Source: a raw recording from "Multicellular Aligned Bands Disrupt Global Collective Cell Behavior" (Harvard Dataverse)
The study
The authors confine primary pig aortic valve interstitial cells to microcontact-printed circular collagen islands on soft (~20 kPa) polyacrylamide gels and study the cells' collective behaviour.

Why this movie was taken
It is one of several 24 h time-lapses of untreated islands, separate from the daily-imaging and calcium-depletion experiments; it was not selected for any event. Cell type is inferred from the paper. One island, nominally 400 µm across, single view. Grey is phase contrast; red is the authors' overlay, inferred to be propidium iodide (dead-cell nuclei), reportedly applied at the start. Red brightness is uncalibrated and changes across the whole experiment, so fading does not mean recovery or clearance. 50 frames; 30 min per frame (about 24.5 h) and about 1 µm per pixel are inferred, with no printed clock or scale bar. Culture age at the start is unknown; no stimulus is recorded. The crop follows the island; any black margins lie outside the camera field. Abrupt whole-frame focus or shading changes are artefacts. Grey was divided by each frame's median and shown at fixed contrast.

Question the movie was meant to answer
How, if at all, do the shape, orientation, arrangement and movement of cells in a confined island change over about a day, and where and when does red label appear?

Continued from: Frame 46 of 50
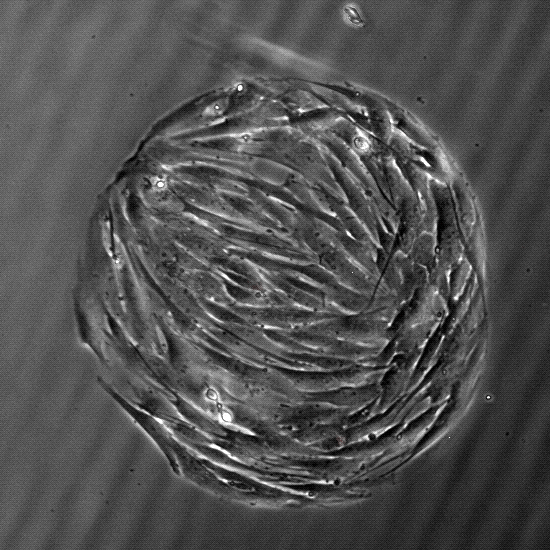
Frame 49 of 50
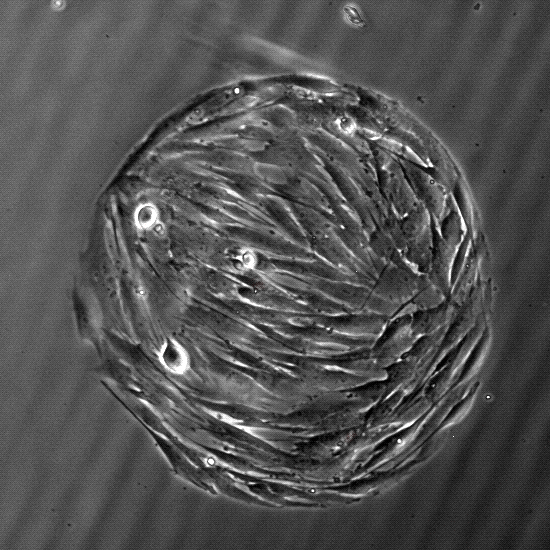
Valve cells are still entering division at the end of the day. The linked pair near the lower rim flattens within 30 min to a ragged outline and a refractile sliver, which fits daughters respreading. By the current frame, two left-flank cells have rounded up strongly: one nearly spherical, the other a teardrop whose tail follows its neighbours, probably a retained attachment. Mitotic entry is likely, but cleavage is not yet visible. On the band, a cell rounds up, then becomes a smaller, lobed body 30 min later. Blebbing or recent division could explain this.

The older left-flank body persists, drifts down the flank and now abuts the spherical cell, so it is separate, perhaps debris or a cell fragment. The upper-right body moves back toward the rim without cleaving.

At the mismatch, the strand thins and fades while angular cells crowd its outer side. A small notch opens at the lower-right rim, perhaps through edge retraction. The central labelled nucleus nearly holds position, while the lower one creeps about 10 µm along the lower rim, probably carried by its neighbours; no new label appears, and the rim-and-band arrangement endures.

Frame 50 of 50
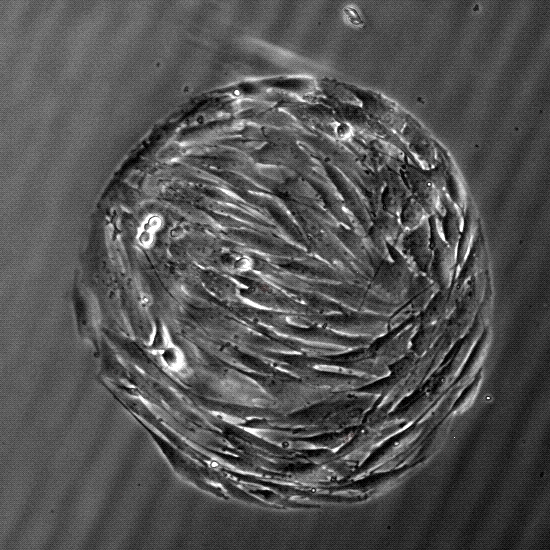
Both rounded left-flank cells proceed through division, so the island is still proliferating when the movie ends. The spherical cell becomes a tight pair of smaller bodies within 30 min, confirming mitosis. Its axis lies oblique to the flank and band cells, another exception to division along neighbours, although rotation after cleavage is possible. The teardrop becomes a round body beside a forked, spreading one along its former tail. These are probably unequally spread daughters, oriented by the retained attachment, but a retracting tail could look similar.

The lobed band cell persists, and the upper-right body again drifts inward without cleaving. At the mismatch, thin strands still bridge angular cells.

Over about a day, cells turned over their shapes and contacts while the rim-and-band arrangement endured, suggesting that confinement and neighbour alignment repeatedly restore local order. They did so while the outer ring crept counter-clockwise by roughly 65 µm, so cells circulated slowly through a pattern that did not turn with them. The central labelled nucleus moves slightly toward the converging end, while the lower one stays put. No new label appeared in the notes, but uncalibrated fading could hide weak or late death.

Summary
Valve interstitial cells adhere only to the printed collagen. Their alignment to the edge and to neighbours probably sets the curved rim bundles and central band present at 0 h, with a mismatch where band and steep cells meet. A second one sits where the band fans out near the opposite rim. Both behave as +1/2 orientation defects, the pair found in other spindle cells grown in discs (PMC8767198), and both last to the end. Cells kept rounding up, dividing and respreading within this layer. The first convincing division came at about 3.5–5 h. Rounding surged around 8 h and again at 11.5 h, slowed at about 18–19.5 h, then resumed and continued to 24.5 h. Daughters usually flattened within 30–60 min along the local direction.

The mismatch lasted but wandered: about 85 µm from the island's centre at 0 h, roughly 150 µm at 9 h, 75 µm at 19 h and 120 µm at the end. It was a sharp tip at 11.5 h, a jagged seam at 16 h, and by 18 h was bordered by broad, angular cells; at 24.5 h it is more diffuse. Meanwhile the outer ring of cells crept counter-clockwise by about 65 µm (2–3 µm per hour), while the core moved much less. The central labelled nucleus moved back and forth, ending displaced by roughly a tenth of the island's diameter, away from the mismatch. The lower one crept about 25 µm in the same sense as the outer ring. Neighbours probably carried both.

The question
The movie answers it partly. Shape changes are clear: spindle cells round, divide and respread (frames 8–11, 15–20, 36–37, 49–50). Overall orientation persists while contacts, and the mismatch's form and position, change (frames 1, 24, 33, 37, 50). Movement combines local, partly reversible shifts in the band with slow, one-way circulation of the outer cells; the pattern itself does not turn with them. Individual cells were not tracked and sampling every 30 min hides fast events. Presumed propidium iodide marks three sites at frame 1: one on the band and two near the lower rim. One is only a trace by frame 6, drifts about 30 µm toward its lower-rim neighbour and is lost after frame 18. The others are invisible at frames 21–25 and faintly visible again from frame 26; two sibling islands lose and regain label at the same times, so this is an imaging effect. I saw no new site, but uncalibrated brightness and dye given only at the start cannot exclude later death.

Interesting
1. Most resolved pairs lay along local cell axes, several after cells kept thin tails. In other cells, retraction fibres help position the spindle and guide respreading into the mother's footprint (PMC7614879). Rim and flank pairs (frames 22, 24, 50) were exceptions. Moderately sure of the trend, unsure of the cause. Test: image chromatin, tubulin and retraction fibres every 2–3 min, and compare spindle angle with pre-mitotic axis after perturbing integrins.

2. The outer ring circulated in one sense although both orientation defects stayed. One sibling island showed weaker drift the same way and another almost none, so it is not an instrument effect, but a handedness cannot be claimed. Cells outside the mismatch also became broad and angular while rim cells stayed elongated, perhaps from competing alignment cues. Confident of the drift and shapes, not the causes. Test: track labelled nuclei, map orientation, traction and α-smooth muscle actin across many islands, and use elliptical islands to shift the defects.

3. Repeated divisions added cells while island area changed by only a few per cent. Cells may become smaller, stack, or be lost unlabelled. Moderately sure there is net gain, though cells were not counted. Test: track nuclei in 3D with fresh death dye. EdU pulses would also show whether the surges are synchronous or chance.

